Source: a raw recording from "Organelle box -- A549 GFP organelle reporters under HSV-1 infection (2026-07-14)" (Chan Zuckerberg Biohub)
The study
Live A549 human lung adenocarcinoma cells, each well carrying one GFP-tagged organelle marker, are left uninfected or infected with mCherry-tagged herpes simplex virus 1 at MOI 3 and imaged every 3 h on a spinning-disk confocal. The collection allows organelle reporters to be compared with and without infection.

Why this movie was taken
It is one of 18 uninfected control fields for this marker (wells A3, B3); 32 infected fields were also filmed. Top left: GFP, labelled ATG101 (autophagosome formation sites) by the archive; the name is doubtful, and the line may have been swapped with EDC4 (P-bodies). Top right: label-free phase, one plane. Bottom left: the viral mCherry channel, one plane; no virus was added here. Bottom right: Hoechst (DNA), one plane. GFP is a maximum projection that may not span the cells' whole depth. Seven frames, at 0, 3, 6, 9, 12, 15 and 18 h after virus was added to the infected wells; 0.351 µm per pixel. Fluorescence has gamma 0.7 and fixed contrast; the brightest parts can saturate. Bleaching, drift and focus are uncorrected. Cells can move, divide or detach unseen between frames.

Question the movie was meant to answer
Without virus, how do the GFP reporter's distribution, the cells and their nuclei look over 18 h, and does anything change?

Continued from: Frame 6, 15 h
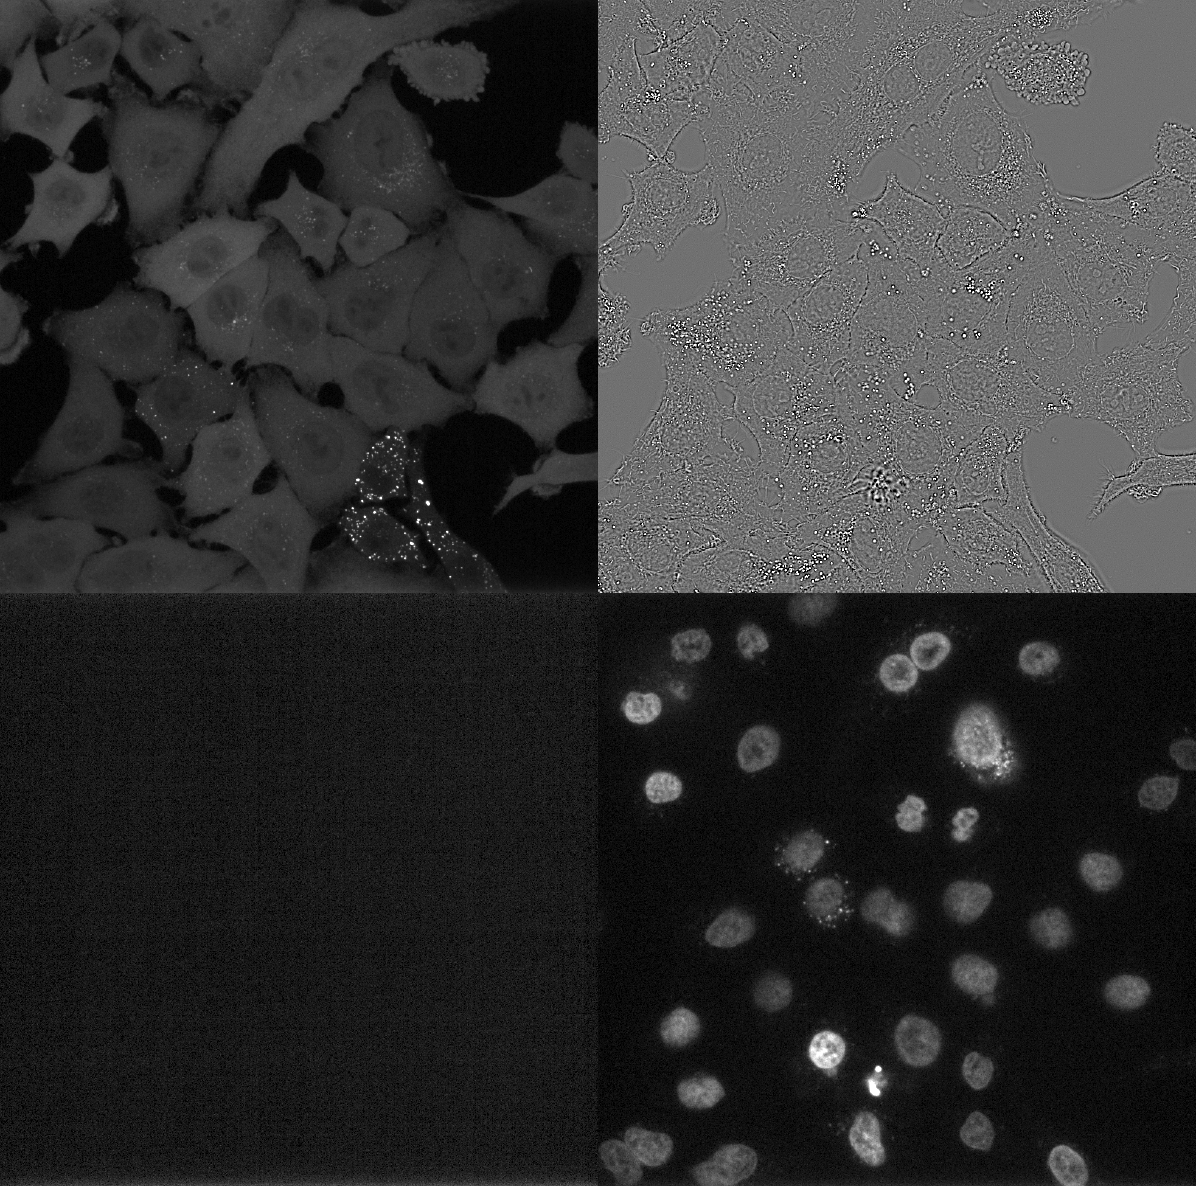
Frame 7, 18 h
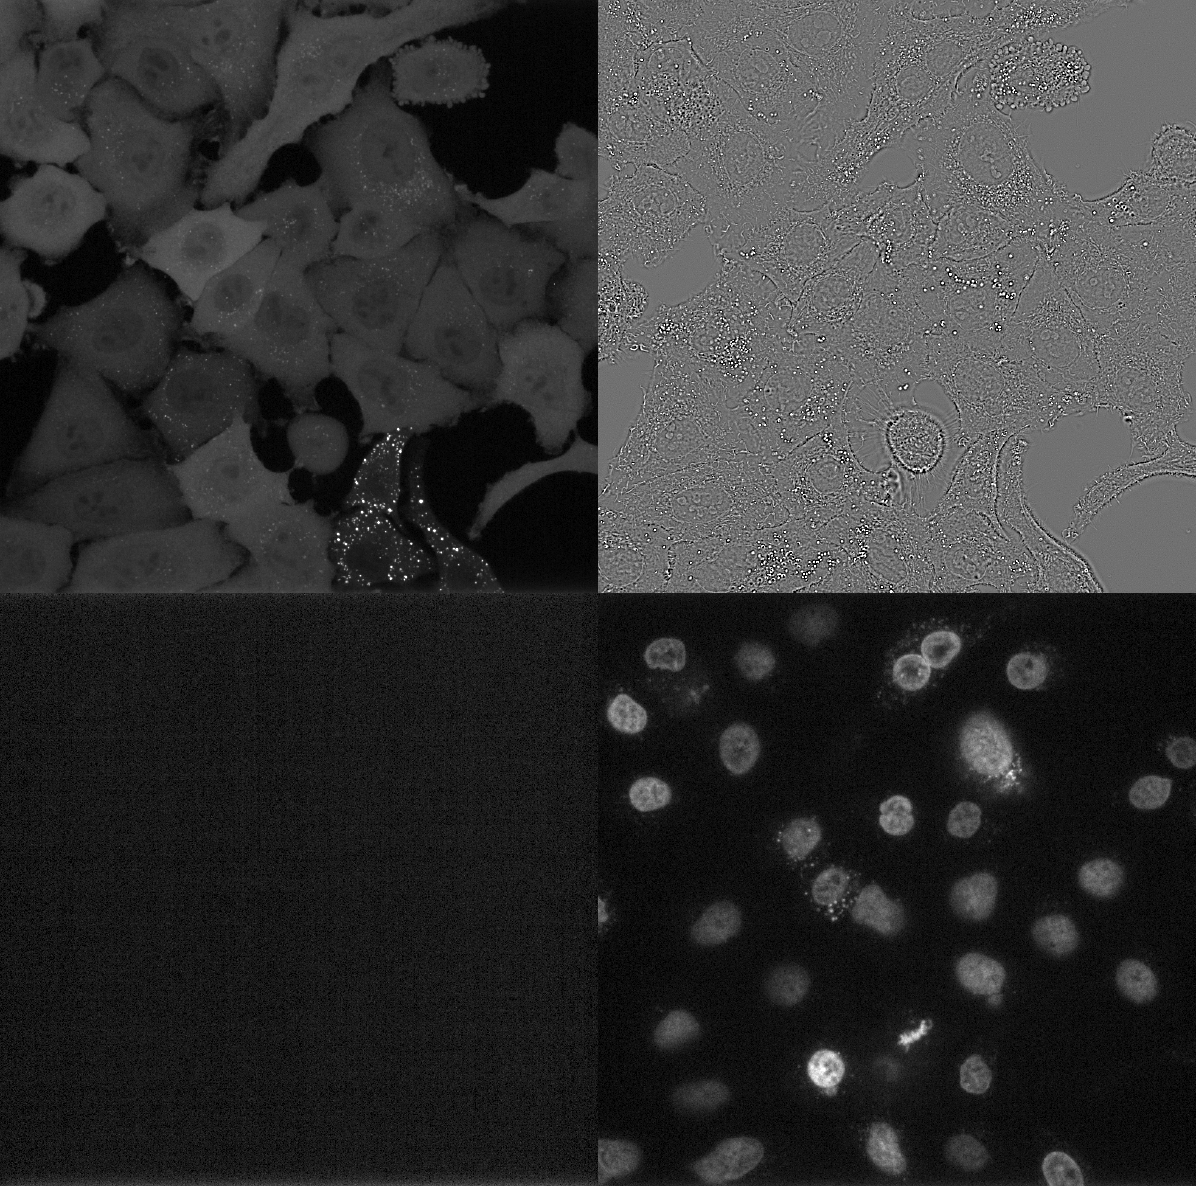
The culture is still dividing at 18 h: a spread cell beside the punctate pair has rounded up, with its chromosomes aligned in a ragged metaphase plate and probable retraction fibres still holding it to the substrate. Its reporter is mostly diffuse, but about eight small foci remain, no fewer than were detected around its nucleus at 15 h. As in the mitotic cell at 6 h, foci have not fully dissolved at metaphase. The central daughters' nuclei have rounded as they settle into interphase, although one keeps a cleft, and they hold small puncta.

The two punctate daughters keep bright foci, so their inherited state is stable. The intensely Hoechst-bright apoptotic remnants have gone, leaving a faint blur and a smaller vesicle cluster; they were probably degraded or displaced, though loss from focus is possible. Of the two Hoechst-bright nuclei, the lobed one is now about half as bright as the other. The upper-right cell still blebs around an intact nucleus.

Over 18 h, uninfected cells spread from about 47 to 83% cover and proliferated, with occasional probable death and no viral signal. Outside the punctate cells, foci remain at about a quarter of their 0 h density, although the diffuse signal is slightly above its starting level. The early loss of foci therefore lasted, and the reporter's identity remains unresolved.

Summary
Uninfected A549 cells spread, made contact and proliferated. In most of them the reporter forms a diffuse pool with small puncta, which were most abundant at 0 h and also vary with cell and division stage. Either candidate could do this: ATG101 gathering at autophagosome formation sites, or EDC4 in P-bodies.

Sparse, elongated cells at 0 h flattened, and cell cover rose from about 47% to 83% by 18 h. One cell was in mitosis at 6 h and was two interphase daughters by 9 h. Three other pairs had appeared by then, a right-edge cell was dividing at 12 h, and five more pairs arose between 12 and 15 h. Another cell reached metaphase at 18 h. Both mitotic cells had mostly diffuse reporter with a few small foci. Foci were sparse in some new daughters and more numerous later. Two strongly punctate cells were present from the start; one divided before 15 h, and both daughters kept bright foci, as did the undivided neighbour. A reporter-poor cell shrank at 3 h and was replaced by a vesicle mass at 6 h. Compact, probably apoptotic DNA bodies lay there from 9 to 15 h and were no longer distinct at 18 h. No viral signal appeared.

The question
The movie answers this largely. Most cells keep diffuse reporter with variable puncta, but the puncta are not constant. Outside the strongly punctate cells their density fell from about 32 to 5 per 1,000 µm² between 0 and 3 h and was still only about 9 at 18 h. Other uninfected fields in wells A3 and B3 also fell and stayed low. The diffuse signal dipped by about a quarter at 3 h and recovered by 9 h, so bleaching does not explain the loss. Early relief from handling stress is one possibility; flattening and focus may contribute, and a partial rise at 12 h, shared by other fields, could be focal. A fall in foci after 0 h in infected wells therefore need not be viral. The other clear changes are spreading, division (6, 9, 12, 15, 18 h) and occasional probable death (3–15 h). Most interphase nuclei stay oval, while lobed, paired and Hoechst-bright nuclei occur from 0 h, so such features in infected wells need not be viral either. The three-hour gaps hide transitions, one field cannot give rates, and the marker's identity stays unresolved.

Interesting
1. Bright foci are inherited. Both daughters of one strongly punctate cell have them at 15 and 18 h. In U2OS cells, P-body numbers are not remembered across division (PMC3534667), so the lasting trait may be reporter level rather than the foci themselves. A stable expression difference or a subclone would fit; confidence is moderate, from one division. Sort and clone these cells, then measure reporter level and co-stain for DCP1A, WIPI2 and untagged EDC4 and ATG101.

2. Mitotic cells keep a few foci. Both rounded cells (6, 18 h) hold about six to eight small ones. P-bodies disassemble in mitosis (PMC3534667) and autophagosome formation is repressed (PMC7138195), so the persistence is unexpected for either marker. Yet one lower-left mother's 25 foci became 7 in her new daughters, so loss may vary or come later. Confidence is moderate, because rounded cells may exceed the projected depth. Image full-depth stacks every few minutes, with DCP1A and WIPI2 markers and an unlabelled control for autofluorescence.

3. Some cells with unusual nuclei persist undivided. Touching twin nuclei in one cell last from 0 to 18 h. Two Hoechst-bright nuclei also persist and lose their clumped look; one stays bright, while the lobed one dims to about half its level by 18 h. The twins may reflect failed cytokinesis. The bright nuclei could have extra DNA or weaker dye efflux, since A549 cells have functional ABCG2 that exports Hoechst (PMC4633241). Persistence is fairly certain, the causes speculative. Test with a membrane label, longer tracking, DNA content after fixation and an ABCG2 inhibitor.

